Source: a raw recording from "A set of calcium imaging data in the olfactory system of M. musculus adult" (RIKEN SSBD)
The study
In vivo two-photon GCaMP imaging of the adult mouse olfactory system (sensory neurons, their axon terminals, mitral/tufted cells), comparing activity during different nasal airflows and odor dilutions.

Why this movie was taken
It is one of many recordings, not chosen for what it shows. It films olfactory bulb mitral/tufted cells (dendrites in glomeruli, inferred) with amyl acetate 1:10000 and one artificial sniff per 0.6 s (both inferred from labels, sniff timing also from signals). GCaMP variant not recorded. Both panels show the same 509 x 24 µm strip, 0.66 µm per pixel. Top: gray fluorescence, lightly smoothed. Bottom: dF/F against the 41-46 s mean, 4 µm blur: black no change, red +30%, yellow +80%, white +150% or more, blue -25%, cyan -50%. 188 frames, 0.106 s apart, each the mean of 3 scans, cover 41.0-60.8 s of 315 s. Odor onset, first of six, is inferred at about 48 s; no stimulus trace. No motion or bleaching correction.

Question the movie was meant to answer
Does fluorescence change around the inferred odor time or with the sniff cycle, and where along the strip?

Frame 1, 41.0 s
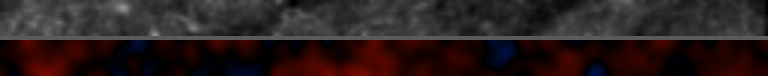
The strip probably crosses several glomeruli of the olfactory bulb, where sensory axons expressing the same odorant receptor converge and release glutamate onto the apical dendritic tufts of mitral and tufted cells. In these output neurons, depolarization and spiking open calcium channels, and GCaMP brightens as calcium rises, a slower and smoothed report of firing. Periglomerular and short-axon cells normally shape this drive by inhibition. In other work, nasal airflow alone can pace the circuit, mainly because sensory neurons respond to pressure changes in the nose [PMC8007577], and odor adds receptor-specific input to selected glomeruli. The experiment asks how diluted amyl acetate changes these dendrites' activity when air is drawn through the nose, here apparently in 0.6 s sniffs.

About 7 s before the inferred odor onset, the dendrites appear to be near rest: resting GCaMP fluorescence is dim and mottled, with a few brighter spots that may be dendrites, other processes or small cell bodies. Calcium signal is slightly above the 41–46 s mean along several stretches, by about 10% at most, and slightly below it in small patches. The broader elevations could be spontaneous or sniff-driven activity, but photon noise or slight tissue movement could also contribute; one frame cannot show whether they follow the sniff.

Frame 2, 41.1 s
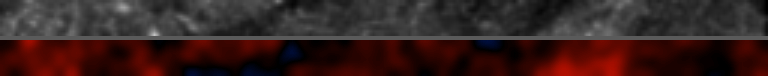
Dendrites in the farther stretch of the strip, and more weakly at the near end, probably took up calcium together over this tenth of a second. GCaMP signal in the farther stretch rose from near the reference mean to roughly 10–20% above it, across about 75 µm. That width suits a single glomerulus, where mitral and tufted tufts share sensory input and are coupled electrically and by spilled-over glutamate, so they tend to depolarize together. The small bright processes inside the patch brightened almost in place, which argues against a sideways shift but not against a change in focal depth. The outer part of the near end gained about 5–10% at the same moment.

Meanwhile, the elevation in the middle of the strip weakened slightly, so the whole strip did not simply brighten. The middle may be peaking at a different moment from the two ends. Because this precedes the inferred odor onset by about 7 s, airflow or spontaneous firing is a likelier drive than amyl acetate. Only a return about every 0.6 s would tie it to the sniff.

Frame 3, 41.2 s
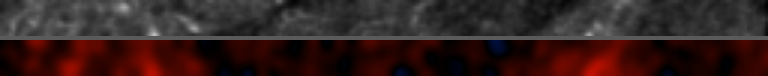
Both presumed glomerular groups that brightened a moment ago are still elevated, which is expected if their mitral and tufted dendrites really took up calcium: even a short burst of firing should outlast one frame of GCaMP signal. The farther stretch stays roughly 10–20% above the reference mean at its core, and its flanks have slipped by only a few percent, within frame-to-frame noise, so calcium there is near a plateau. That small change says little about the patch's true width.

The near end holds about 10% above its mean, with the gain now reaching a bright process farther in that has not moved sideways. The two ends therefore rose in step, as a shared drive such as the sniff, or a shared movement, would make them, while the middle stays only slightly raised. No sniff-locked rhythm can be judged yet.

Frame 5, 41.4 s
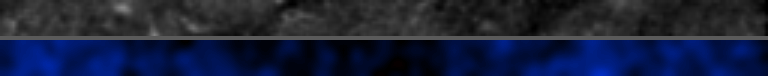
The dendrites near both ends of the strip lost signal together, either because their calcium fell or because they moved out of focus. GCaMP there went from about 10–20% above the reference mean to roughly 10% below it in 0.2 s, passing near the mean halfway, while the middle stretch fell much less. A sniff-driven rhythm could do this: as sensory input and firing lapse, pumps and exchangers clear calcium, and a trough below an average that includes the peaks is expected.

The displayed fluorescence fell by about a fifth. Whether GCaMP could dim that fast depends on its variant, which is not recorded. Bright processes faded almost in place, and one in the farther stretch nearly vanished, so a focal shift from breathing or pulse could contribute. Uneven loss makes a purely uniform brightness change unlikely.

This shared drop weakens my earlier suggestion that the stretches peak at different moments. Only recurrence can tie it to the sniff.

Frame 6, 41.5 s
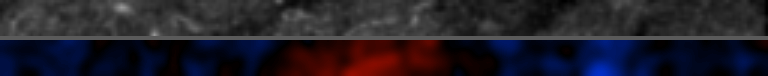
Mitral and tufted dendrites in the middle of the strip probably took up calcium together. GCaMP there rose from just below the reference mean to roughly 5–15% above it across about 110 µm, wide enough for one large glomerulus or two neighbours. A rise within 0.1 s is plausible because calcium enters and binds GCaMP faster than it clears. Thin processes there brightened with little sideways shift, though a focal change could still bring them out.

Dendrites toward both ends recovered only partly, and the core of the farther stretch stayed about 15% below its mean, so this is not a uniform brightening. That revives the idea, which I weakened last time, that different glomeruli peak at different moments.

The middle was also slightly elevated at 41.0 s, about 0.5 s earlier, close to the inferred 0.6 s sniff. One return of this small size cannot establish sniff locking, and it precedes the inferred odor.

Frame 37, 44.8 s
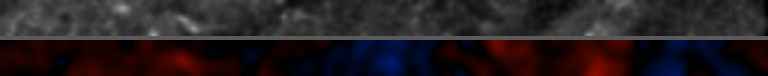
Before the inferred odor, the mitral and tufted dendrites are still cycling around rest rather than moving to a new activity level, and the cycle now repeats: the ends of the strip have risen and fallen about every 0.6 s since 41.5 s. At 44.7 s GCaMP reached about 5–15% above the reference mean in patches toward both ends, 0.2–0.3 s after a trough about 10% below it, and it is already slipping back, while the middle is a few percent below. This suits sniff-paced input: a volley arrives, calcium enters, then pumps clear it. The dimmer tissue between stretches swings weakly in step, perhaps from sparse dendrites or out-of-focus light. The middle swings least and on different timing.

Tissue tilting through focus could mimic such a rhythm. However, a round, bright, cell-body-like spot inside the near end changes only about a quarter as much as the neuropil around it, and bright processes in the middle hardly change. That favours calcium over movement as the main cause, although the rounder body would also be less sensitive to a small focal shift.

One patch about 20 µm wide, between the middle and the farther stretch, stays near or above its mean while the ends pass through their trough. Local calcium or focal drift could explain it.

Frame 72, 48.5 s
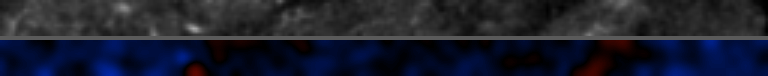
The mitral and tufted dendrites have gone through about six more small 0.6 s cycles since 44.8 s, with no clear added response to amyl acetate. In the latest one, GCaMP was roughly 5–10% below the reference mean along most of the strip at 48.0 s, climbed to about 5–15% above it over the middle and the far half by 48.2–48.3 s, and is now slightly below it nearly everywhere. The near end barely rose above its mean this time. A sniff could drive this through a brief volley of sensory input, then calcium clearance. Most of the strip moved together, but the far end peaked about 0.1 s before its neighbours, so some difference in glomerular timing remains possible.

The fall took only about 0.2 s, and a thin curved process in the middle appeared at the peak and then faded. One bright process has contracted to a compact spot, so focal movement may contribute.

If odor began near 48 s, delivery, the next inhalation and receptor transduction could still be delaying a response; weak drive or unresponsive glomeruli are alternatives.

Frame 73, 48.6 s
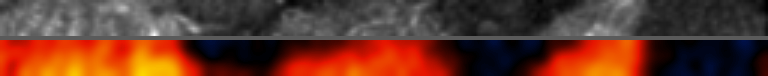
The mitral and tufted dendrites have probably begun their amyl acetate response, as an odor-laden sniff drives synchronized calcium entry in selected glomeruli. Within about 0.1 s, GCaMP rose from slightly below the reference mean to about 30–70% above it across 130 µm at the near end, about 20–55% in a farther stretch some 65 µm wide, and about 10–40% across 100 µm in the middle. This is several times the earlier swings. The lag of about 0.6 s after the inferred onset suits delivery, inhalation and receptor transduction, and the rise begins from the trough of the small cycle, when the next sniff-paced rise was due.

The gaps of about 60–70 µm between these stretches, and most of the last 80 µm at the far end, stay near or slightly below their mean. Bright processes intensify almost in place, so focal movement is unlikely to explain most of the rise. The sharp borders suit odor-driven glomeruli separated by unresponsive glomeruli or by tissue with few labelled dendrites; the widest stretch could contain two glomeruli. Active inhibition is not needed to explain the quiet gaps.

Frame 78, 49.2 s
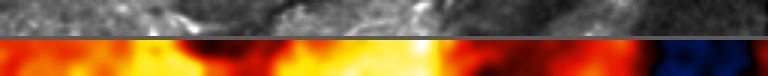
The mitral and tufted dendrites have passed through the peak of what is probably their first odor-laden sniff, and calcium is now being cleared. GCaMP surged within about 0.1 s to roughly 100–150% above the reference mean in all three stretches, beyond 150% in much of the middle, held for about 0.2 s, then fell. A synchronous volley of sensory glutamate, amplified by coupling within each glomerulus, would produce this fast rise and slower decline.

The stretches clear unevenly: the middle still sits around 55–120%, the near end about 35–90%, and the farther stretch about 20–45%. Longer firing or a heavier calcium load could hold the middle up, perhaps from stronger or later receptor input.

The gaps I called quiet also rose, to about 20–60%, so they are not wholly unresponsive; thin processes brighten there, probably dendrites, although out-of-focus light could add signal. The last 80 µm rose only to about 13% and is again slightly below its mean, which supports selective glomerular drive.

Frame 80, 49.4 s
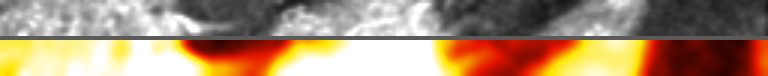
The mitral and tufted dendrites are responding to what is probably a second odor-laden sniff. The surge starts about 0.6–0.7 s after the first, matching the inferred sniff cycle.

The near-end dendrites lead: GCaMP there climbs from about 35–90% above the reference mean to roughly 70–150% in 0.1 s, while the middle barely changes. The middle then jumps beyond 150% almost throughout, and the farther stretch climbs in two steps to about 50–130%. Decaying calcium could mask the start of the middle's rise, but the middle also started late at the first sniff: at 48.6 s it had reached about a fifth or less of its peak, when the other two stretches had reached about a third. Without residual calcium to hide that onset, later sensory input to the middle is the likelier reason. Calcium left from the first sniff probably adds to the new influx.

Bright processes intensify in place, against a focal shift as the main cause. The last 80 µm rises only to about 10–15%, which could be weak drive or out-of-focus light, so selectivity persists.

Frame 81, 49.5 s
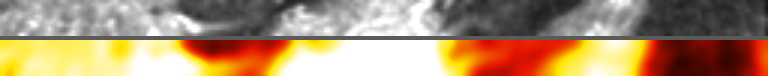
The mitral and tufted dendrites are at the top of their second odor response, with new calcium entry roughly balancing clearance. The middle stretch stays beyond 150% above its reference mean, where the display saturates, so any further rise there is hidden. The farther stretch holds around 105% on average, while the near end, which led, has started down, from about 130% to 120%. That keeps the same order and suits a later or longer-lasting sensory volley in the farther dendrites. The near end's inner 35 µm is highest, at about 130–140%, hinting at a second glomerulus or unevenly driven tufts.

The gap beyond the middle rises from about 38% to 46%. It also rose during the first sniff, so weak dendritic activity or out-of-focus light from its bright neighbours is likely.

Most of the last 80 µm stays near 10–15%, but I overlooked its extreme edge, which holds about 35% in both frames and could be the border of another responding glomerulus.

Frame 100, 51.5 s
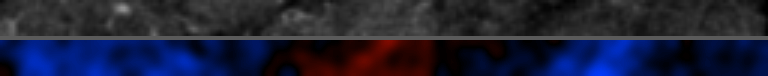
The mitral and tufted dendrites have ended their strong response to amyl acetate, and in some glomeruli calcium has probably fallen below its pre-odor level. The second surge decayed by 49.8 s, and a weak third rise followed at about 50.0 s, one sniff later: the near end regained only a few percent while the far end's last 80 µm reached nearly 20%. Odor still leaving the nose could drive it, as suggested for small transients after odor in other work [PMC6597857]. The last 80 µm rose again to about 17% at 50.6 s, when the odor-driven stretches were already at or below their means. It therefore appears to be a separate glomerulus following the sniff rather than the odor.

By the latest 0.6 s the middle is a few percent above its mean, the near end about 10% below it at the trough, and the farther stretch about 10–20% below throughout, down to about 25% at its core. That deficit keeps the slanted outline of the earlier response and appears within two sniffs of its peak. Its neighbours do not share it, so general bleaching or a uniform focal shift is unlikely. Lasting inhibition or an after-hyperpolarization could lower calcium, but reduced sensory release is a strong alternative: elsewhere, suppressed calcium in mitral and tufted tufts nearly always accompanied reduced glutamate input [PMC8059884]. The middle responded most yet undershoots least, so suppression does not simply scale with excitation.

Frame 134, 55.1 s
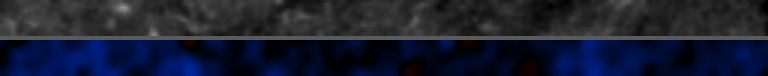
The odor-driven mitral and tufted dendrites remain depressed after the odor while the small sniff rhythm continues, and the undershoot has only partly recovered. Averaged over a sniff, the farther stretch has come back from about 12% below its reference mean to about 9% below, and the near end has hardly changed at about 7% below. Late in the latest cycle both come close to their means, at 55.0 s, and then slip again. This suits slowly fading inhibition, after-hyperpolarization or reduced sensory input. The farther stretch also swings only about half as much with each sniff as it did before odor, which a purely mechanical wobble would not explain. The middle has lost its slight elevation and stays a little below its mean, so slow bleaching or drift could add to the deficit.

The last 80 µm, barely driven by odor, rises with nearly every sniff throughout this interval. At 54.8 s it jumps to about 15–20% above its mean and fades over 0.3 s, about 0.2 s before the near end's weaker peak; on average it leads the near end by about 40 ms and the farther stretch by about 60 ms. Its sharp border, repetition and lead suggest a separate glomerulus with early airflow-paced input, so a lack of labelled dendrites is unlikely to explain its weak odor response.

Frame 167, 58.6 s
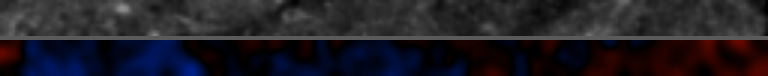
The mitral and tufted dendrites keep their small rhythmic swings after the odor, and both formerly suppressed stretches still sit slightly low. The farther stretch falls about 12% below its reference mean at the trough and climbs just to it at the peak, so averaged over a sniff it is about 5% down, against about 12% soon after the response. Its inhibition, after-hyperpolarization or loss of input has therefore faded in part. The near end averages about 5% below its mean too, and its inner edge, around a bright process, was about 7–17% below through the latest rise. Persistent local suppression could explain that, as could the process drifting out of focus.

The last 80 µm again jumps within 0.1 s, to about 11% above its mean at 58.4–58.5 s, holds for one frame, then falls. It has done so on nearly every sniff since 55.1 s with the same sharp border. This strengthens the case for a separate, airflow-driven glomerulus weakly tuned to amyl acetate. A thin process in the middle appears during the trough and then fades, so breathing-linked focal movement may still contribute.

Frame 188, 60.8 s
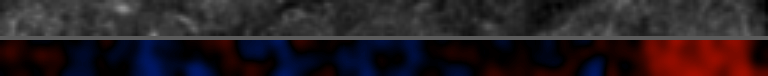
The mitral and tufted dendrites still follow the sniff about 10 s after the response ended, most clearly in the presumed airflow-driven glomerulus at the far end. Its GCaMP signal peaks about 14–17% above the reference mean at 59.6 and 60.2 s, falls about 6% below by 60.6 s, then climbs back to about 16% in two steps. Its return on successive sniffs supports airflow-paced calcium entry. The active patch is about 70 µm wide, with the extreme edge less raised, so that edge may belong to a neighbour.

This glomerulus is already rising at 60.7 s while the farther stretch is still about 11% down; that stretch reaches its mean about 0.1 s later. Earlier sensory input could explain the lead, and a uniform focal shift could not, although the fast shared trough may include movement.

The near end and the farther stretch come back close to their means only at the peak of each sniff. Averaged over the last two sniffs they remain about 5% and 7% below, with no clear further recovery. A remnant of the post-odor suppression or slow drift could account for so small a deficit.

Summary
In olfactory bulb glomeruli, sensory axons excite mitral and tufted dendrites, and GCaMP reports the resulting calcium entry. From 41.0 s to about 48.5 s, the dendrites showed small swings, mostly within 15% of the reference mean, repeating every 0.60 s along most of the strip and only weakly in the middle. They were probably driven by sniff-paced input, with some movement. At 48.6 s, probably as odor-laden air arrived, the near end and farther stretch took up calcium, with the middle slightly behind. They reached about 100–150% or more, partly cleared, and surged again from about 49.3 s. A weak third rise came at 50.0 s. From about 50.2 s the farther stretch fell below its mean, by 10–20% over the next seconds, and the near end sat about 7% low, while the middle stayed slightly raised until about 51.5 s. Reduced sensory release, inhibition or after-hyperpolarization could explain this. Recovery was slow and incomplete: both were still about 5–7% down at 60 s. The far end's last 80 µm, weakly driven by odor, followed the sniff throughout and swung a little more after the odor. The detector offset was not subtracted, so the percentages understate the true changes.

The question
Yes for change, partly for cause. Fluorescence rises strongly around the inferred odor time in three stretches (near end, middle and farther). The gaps follow weakly and most of the last 80 µm changes little. A dip lasting seconds follows in the near end and farther stretch. Fluorescence also cycles every 0.60 s before and after odor, most at the near end, farther stretch and far end, in the gaps too, and least in the middle. The continuous-airflow recording of the same strip lacks this rhythm before odor, so pulsed airflow paces it. A round cell-body-like spot and the middle's processes barely change with the cycle, and the farther stretch's swing halves after odor, both favouring calcium over movement, though movement is not excluded. The large response also has two waves about 0.6 s apart under continuous airflow, so the waves alone do not prove sniff locking; the odor itself may be pulsed. Without stimulus or sniff traces, amyl acetate as the cause is likely, not proven, and this is one presentation.

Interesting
1. Post-odor suppression did not scale with excitation: the middle responded most but did not undershoot at first, while the farther stretch did. Under continuous airflow no such early dip appeared, only a later fall of a few percent, so slow drift may explain part of the late deficit. The early dip is fairly certain, its cause is not; elsewhere, suppressed calcium in these tufts usually went with less glutamate input [PMC8059884]. Compare all six presentations with odor-free trials, image sensory release, and block GABA receptors locally.

2. The far end followed airflow but barely followed odor, and it led the farther stretch by about 60 ms on average. It may be a separate, mechanically driven glomerulus with early input. Confidence is moderate to good for airflow pacing, lower for mechanosensation. Vary clean-air flow and sniff period, with a calcium-insensitive label to track motion.

3. The middle rose later than the near end in both surges, and again under continuous airflow, so its latency looks like a stable property of that glomerulus. The farther stretch rose with the near end in the first surge and slightly later in the second. Confidence is moderate for the middle, low for the farther stretch: frames are 0.1 s apart and the display saturates. Test with faster imaging, unsaturated traces and recorded sniff timing.

